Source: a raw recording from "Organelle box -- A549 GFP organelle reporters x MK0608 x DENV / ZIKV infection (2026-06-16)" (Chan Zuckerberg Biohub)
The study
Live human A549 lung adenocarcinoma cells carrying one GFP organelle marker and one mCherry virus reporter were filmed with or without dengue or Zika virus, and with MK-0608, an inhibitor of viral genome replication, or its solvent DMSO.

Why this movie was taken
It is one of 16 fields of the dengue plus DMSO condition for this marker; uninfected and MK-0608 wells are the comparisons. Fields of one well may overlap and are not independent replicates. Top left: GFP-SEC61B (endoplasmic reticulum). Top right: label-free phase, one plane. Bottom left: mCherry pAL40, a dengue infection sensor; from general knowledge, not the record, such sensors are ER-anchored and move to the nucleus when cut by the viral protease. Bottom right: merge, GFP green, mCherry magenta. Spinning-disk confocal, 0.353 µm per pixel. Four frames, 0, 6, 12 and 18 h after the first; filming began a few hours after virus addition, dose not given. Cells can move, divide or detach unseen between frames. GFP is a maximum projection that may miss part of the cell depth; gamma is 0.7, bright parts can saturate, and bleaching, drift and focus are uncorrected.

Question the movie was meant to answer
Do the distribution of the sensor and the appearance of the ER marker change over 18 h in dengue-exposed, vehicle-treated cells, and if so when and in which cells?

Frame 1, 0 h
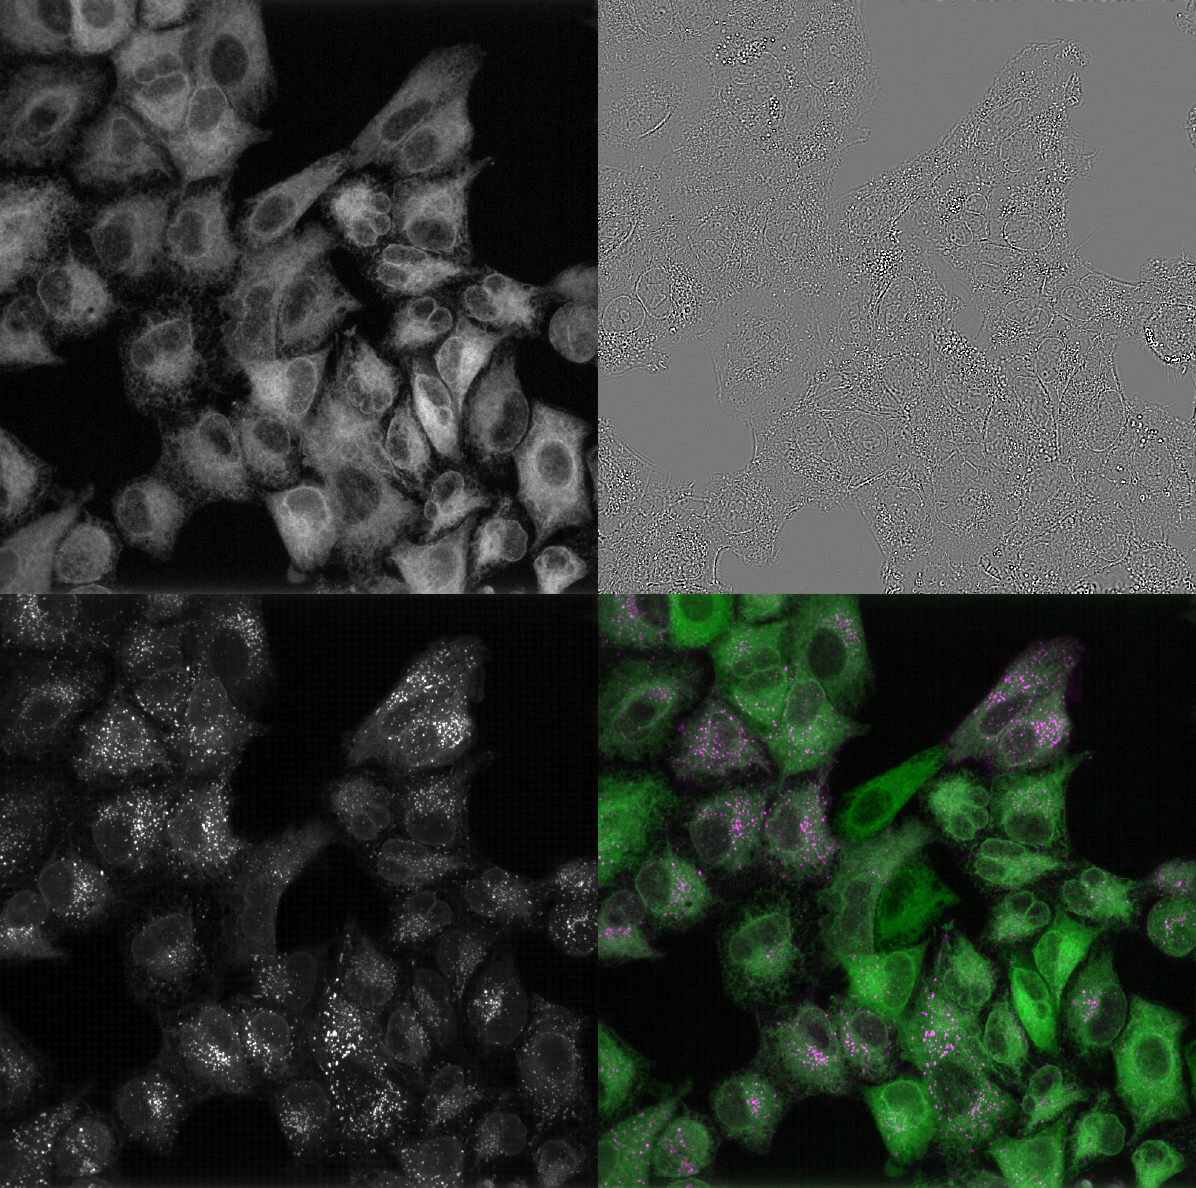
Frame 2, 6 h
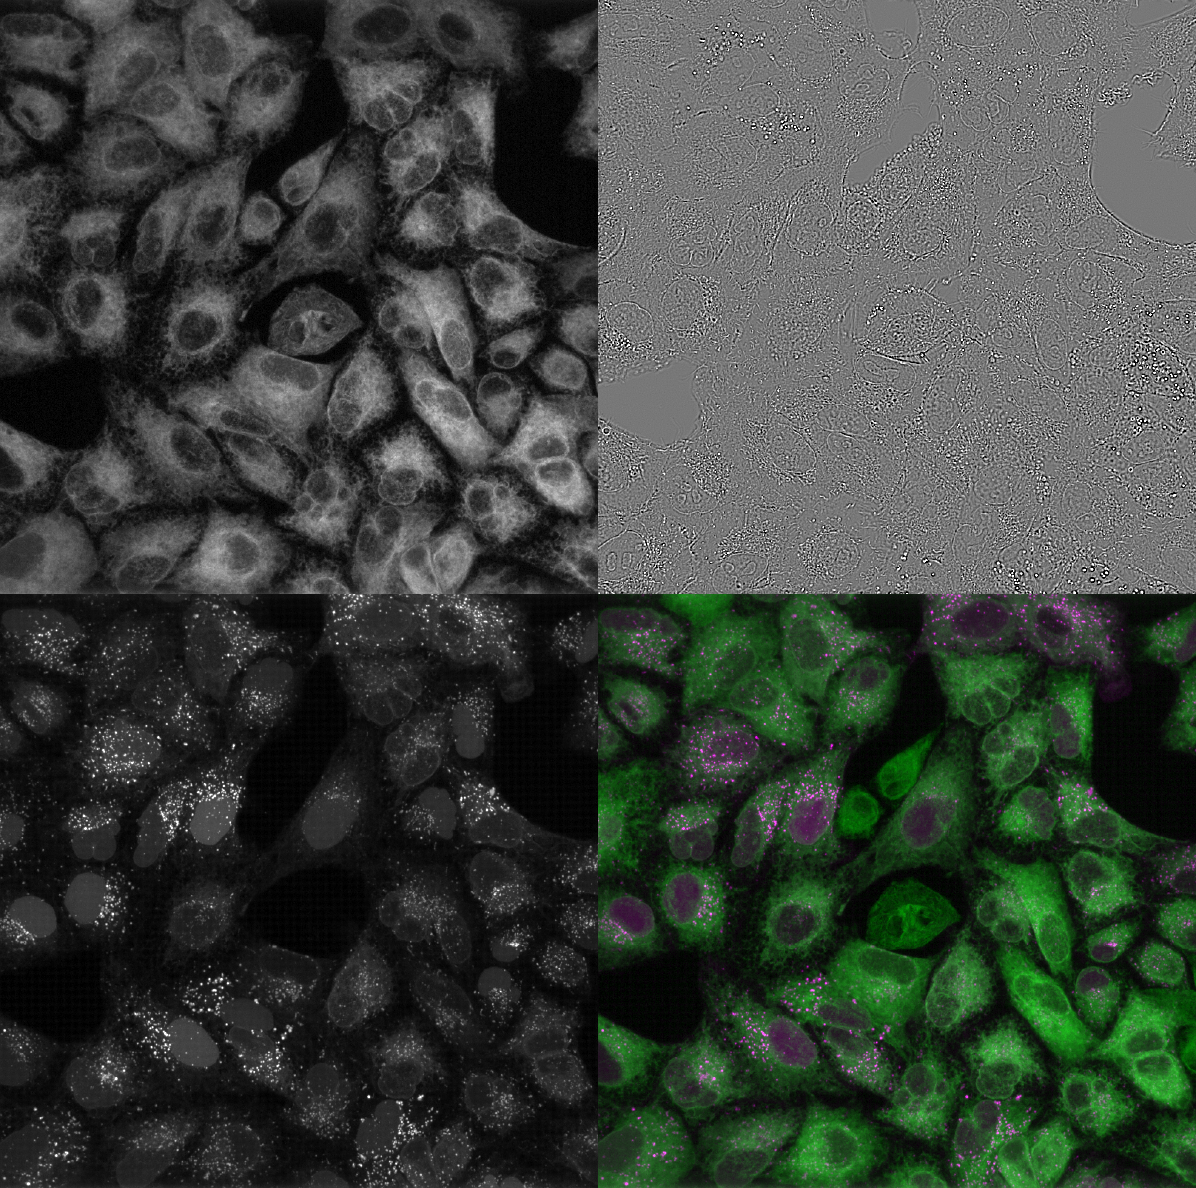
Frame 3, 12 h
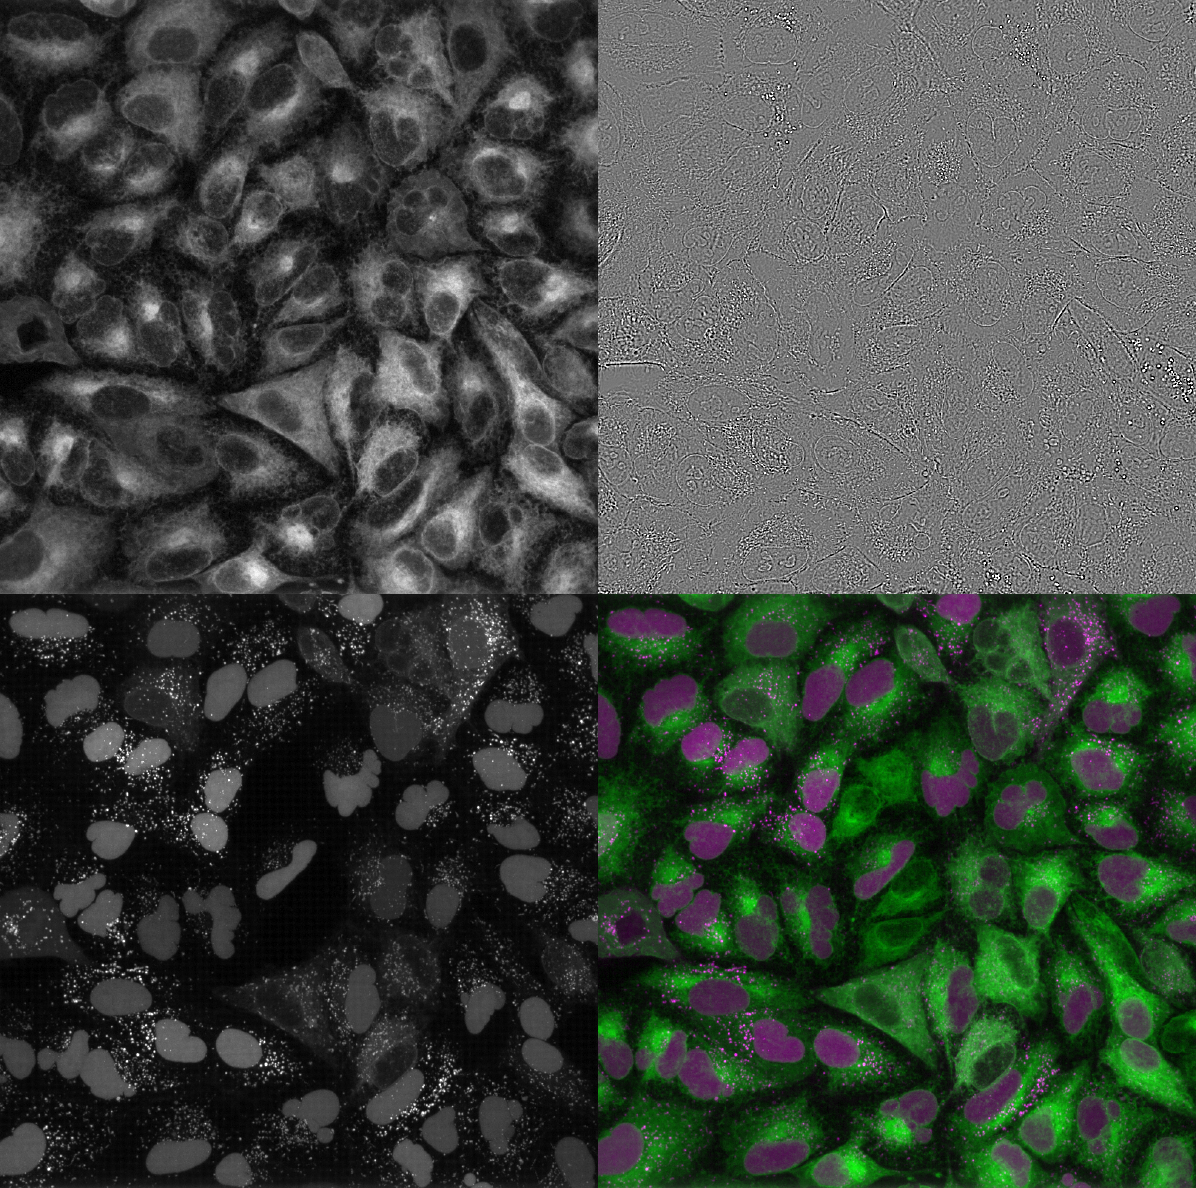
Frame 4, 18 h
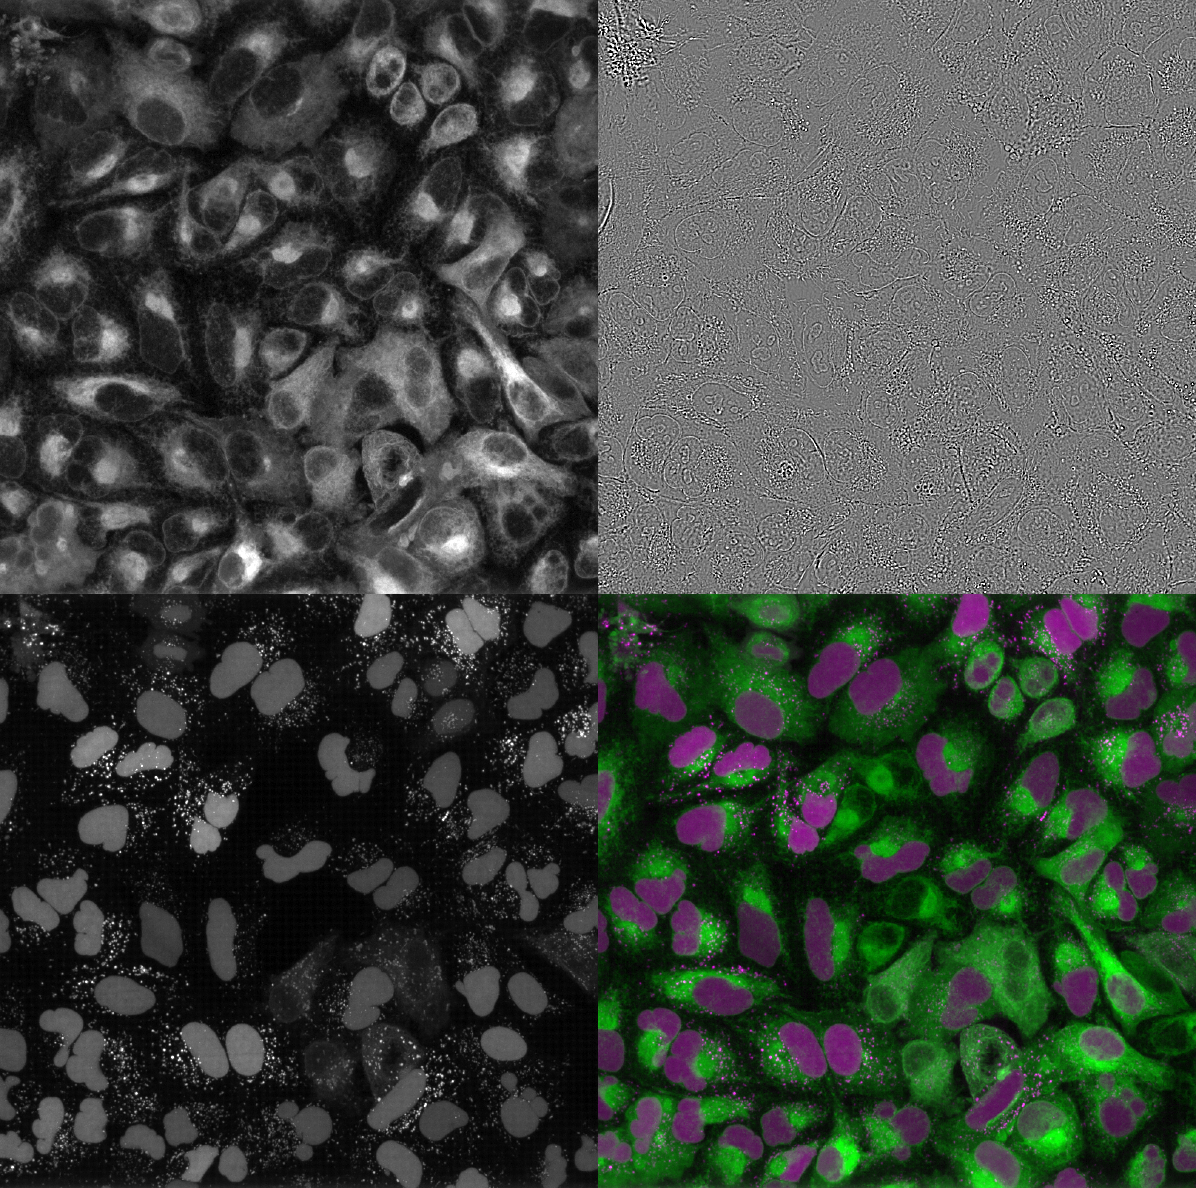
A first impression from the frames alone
A contiguous group keeps the sensor uncut with an even ER, though it touches released cells. Seen: several touching cells hold a cytoplasmic mCherry haze and a uniform SEC61B mesh at 12 and 18 h, while nearly every other sensor-carrying cell has a filled nucleus. At least one cell among or beside them has a filled, lobed nucleus at both times. Inference: independent late infection would leave scattered holdouts. Clustering suggests a shared lineage with low susceptibility, a local interferon-protected patch, or a related clone with uncleavable sensor. Their even ER argues against a sensor fault alone, because a cell with only faulty sensor should still pack its ER. Contact with a released cell for about 6 h or more did not visibly convert them, although one spread cycle may take longer than that.

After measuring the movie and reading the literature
A few neighbouring cells outlast dengue sensor cutting
In one of four dengue-exposed fields examined, a local group of three cells at 12 h and four at 18 h still held an infection sensor outside the nucleus and kept an even endoplasmic reticulum when 64 of 69 counted sensor-carrying cells had switched; why they lag was not tested, and the late tail of infection is explanation enough.

Tests that could name the cause could not be run: there is no lineage tracking, viral stain, interferon readout or later frame. What follows separates what is seen from what is inferred.

Dengue needs its protease to cut its polyprotein, so an ER-anchored sensor that moves to the nucleus marks a cell where viral translation is under way. In four fields, 196 of 210 counted sensor-bearing objects are filled nuclei at 12 h and 249 of 258 at 18 h. By eye, one uninfected field stays uncut and one MK-0608 field is mixed.

Seen: below the field centre, three cells at 12 h and four at 18 h keep a cytoplasmic haze with a dark or rimmed nucleus, and a released cell sits among them at both times. Nucleus-to-cytoplasm ratios are 0.53-1.01 in six of seven cell views, against 1.97-8.03 in five released controls; the seventh, a rounded cell, was not validly measured. At 12 h the group is loose: the triangular cell is separated from the other two by the released cell. Its ER is even, 1.49-1.88, near the uninfected value of about 1.75, against released medians of 2.37 and 2.67. But 4-18% of released cells are equally even, so this argues against, without excluding, a faulty sensor. Uncut sensor with unpacked ER agrees with a similar reporter in U2OS cells (PMC9640912).

The special reading is weaker. With a few holdouts per field, chance predicts about one near pair here at 12 h, and positions are not clustered then (p=0.63 under 100 px). At 18 h they are nominally clustered (p=0.03 to 0.001; after merging presumed sisters, 0.009-0.09 at 100-200 px and no pair at 80 px), for a group chosen by its looks. This counts against pure chance. A lasting group recurs in 0 of 3 other fields, with little power: those fields hold only four retainers at 18 h. They do show a nominal excess of near pairs at 12 h (p=0.015-0.08), so some local correlation is possible.

Nearness to released cells is uninformative: all 23 scored retainers have 2-7 filled objects within 35 µm, and 6 h may be shorter than one round of spread.

I commit to the tail of asynchronous infection, placed together by chance and perhaps division (about 60%; untested). Related or locally slower cells are the best rival (22%). Interferon has no readout. GFP maximum projection may influence ER evenness, but would not easily empty a nucleus of sensor. No paper accompanies the record. What remains new is one local group in one of four fields; deciding needs all 16 fields scored blind, tracking at 10-20 min, and NS3 or dsRNA with an interferon-response stain.

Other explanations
1. Related cells, or a local neighbourhood, sharing low susceptibility or slower infection. About 22%. For: 18 h clustering; nominal 12 h pairs in the other fields; similar patch GFP in valid points (95-134 grey levels; released cells read 82-165, so weak). One GFP-bright contiguous group in the MK-0608 field stays uncut (by eye), though many cells there were uncut. Against: no lasting group in three fields; 12 h positions in this field not clustered; lineage untested.

2. Local interferon protection. About 7%. For: contiguous and even ER. Against: released cells lie inside and beside the group and secreted interferon should act more widely. Untested: no readout.

3. Clone with an uncleavable or poorly imported sensor. About 5%. Against: group ER 1.49-1.88 against medians 2.37 and 2.67 in released cells. Not excluded: 4-18% of released cells are equally even, and early infection before packing could coincide.

4. Overlap or projection artefact. About 6%. Against: nuclear outlines dark or rimmed in mCherry match GFP nuclei in 6 of 7 cell views; the rounded fourth cell at 18 h is the weakest. A projection could add a neighbour's haze, but cannot easily empty a nucleus.

The reader's step that independent late infection must leave scattered holdouts does not hold: chance alone predicts about 0.9 pairs under 100 px and 2.3 under 150 px in this field at 12 h. Nearness to released cells is also uninformative: 23 of 23 scored retainers (12 and 18 h together) have 2-7 filled objects within 100 px; true contact was not measured.

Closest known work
Nearest opened: PMC9640912 (by passages): FlavER, an ER-anchored dengue protease sensor in live U2OS cells. Same: release to the nucleus from about 8 h, half-maximal at about 14 h on average, correlated with perinuclear ER increase; mock cells stay uncut. Differs: U2OS, MOI 10; no passage read treats spatial grouping of holdouts. What is left as new is only the local grouping of a few holdouts in one A549 field.
PMC10754076 (by passages): Zika concentrates ER into perinuclear replication compartments while uninfected cells keep continuous networks. Differs: no protease sensor or holdout analysis in the passages read.
PMC7600424 (by passages): enterovirus version of an ER release reporter; different virus.
PMC5826272 (found in a check, NOT opened): abstract reports extreme heterogeneity in dengue and Zika abundance across cultured cells; sequencing.
PMC9682998 (found in a check, NOT opened): interferon protects bystander A549 cells, with RSV and influenza.
No paper found on contiguous dengue-sensor holdouts; the open-access keyword search is limited.

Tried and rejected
Display-scale artefact: rejected by ratios after undoing gamma. Double counting through field overlap: no strip match above 0.47, no positive control. Clustering as a general property: pooled 12 h p=0.10-0.21; pooled 18 h p=0.002-0.075, driven wholly by the main field; without it, 12 h p=0.015-0.08 (few pairs) and 18 h no pairs, from 4 retainers. Phase panel: nothing clearly distinguishes the group. Lineage back to 0 h: not reliable at 6 h spacing.

Scoring limits: retainers were hand-picked, not blind, by eye rather than by a fixed ratio. Two left-out 12 h cells had low ratios (main 395,140: 1.07; C9 200,150: 1.17) because their nuclei looked partly filled; C14 18 h retainers (1.59, 1.59) and one C9 (1.54) were kept; C15 (400,258; ratio 4.12) and the C9 dividing pair at 18 h were left out. Two measured main-field 12 h cells with ratios 3.19 and 2.41 were also left out. The S5 edge cell (1.06) was kept. Permutation was not rerun with other choices. Lobed filled nuclei may be split and lower the retainer fraction.

Projection and excerpting: GFP is a maximum projection that may miss depth, so ER evenness can be affected; how mCherry was projected is not stated. Four fields of one well and two late time points are an excerpt.

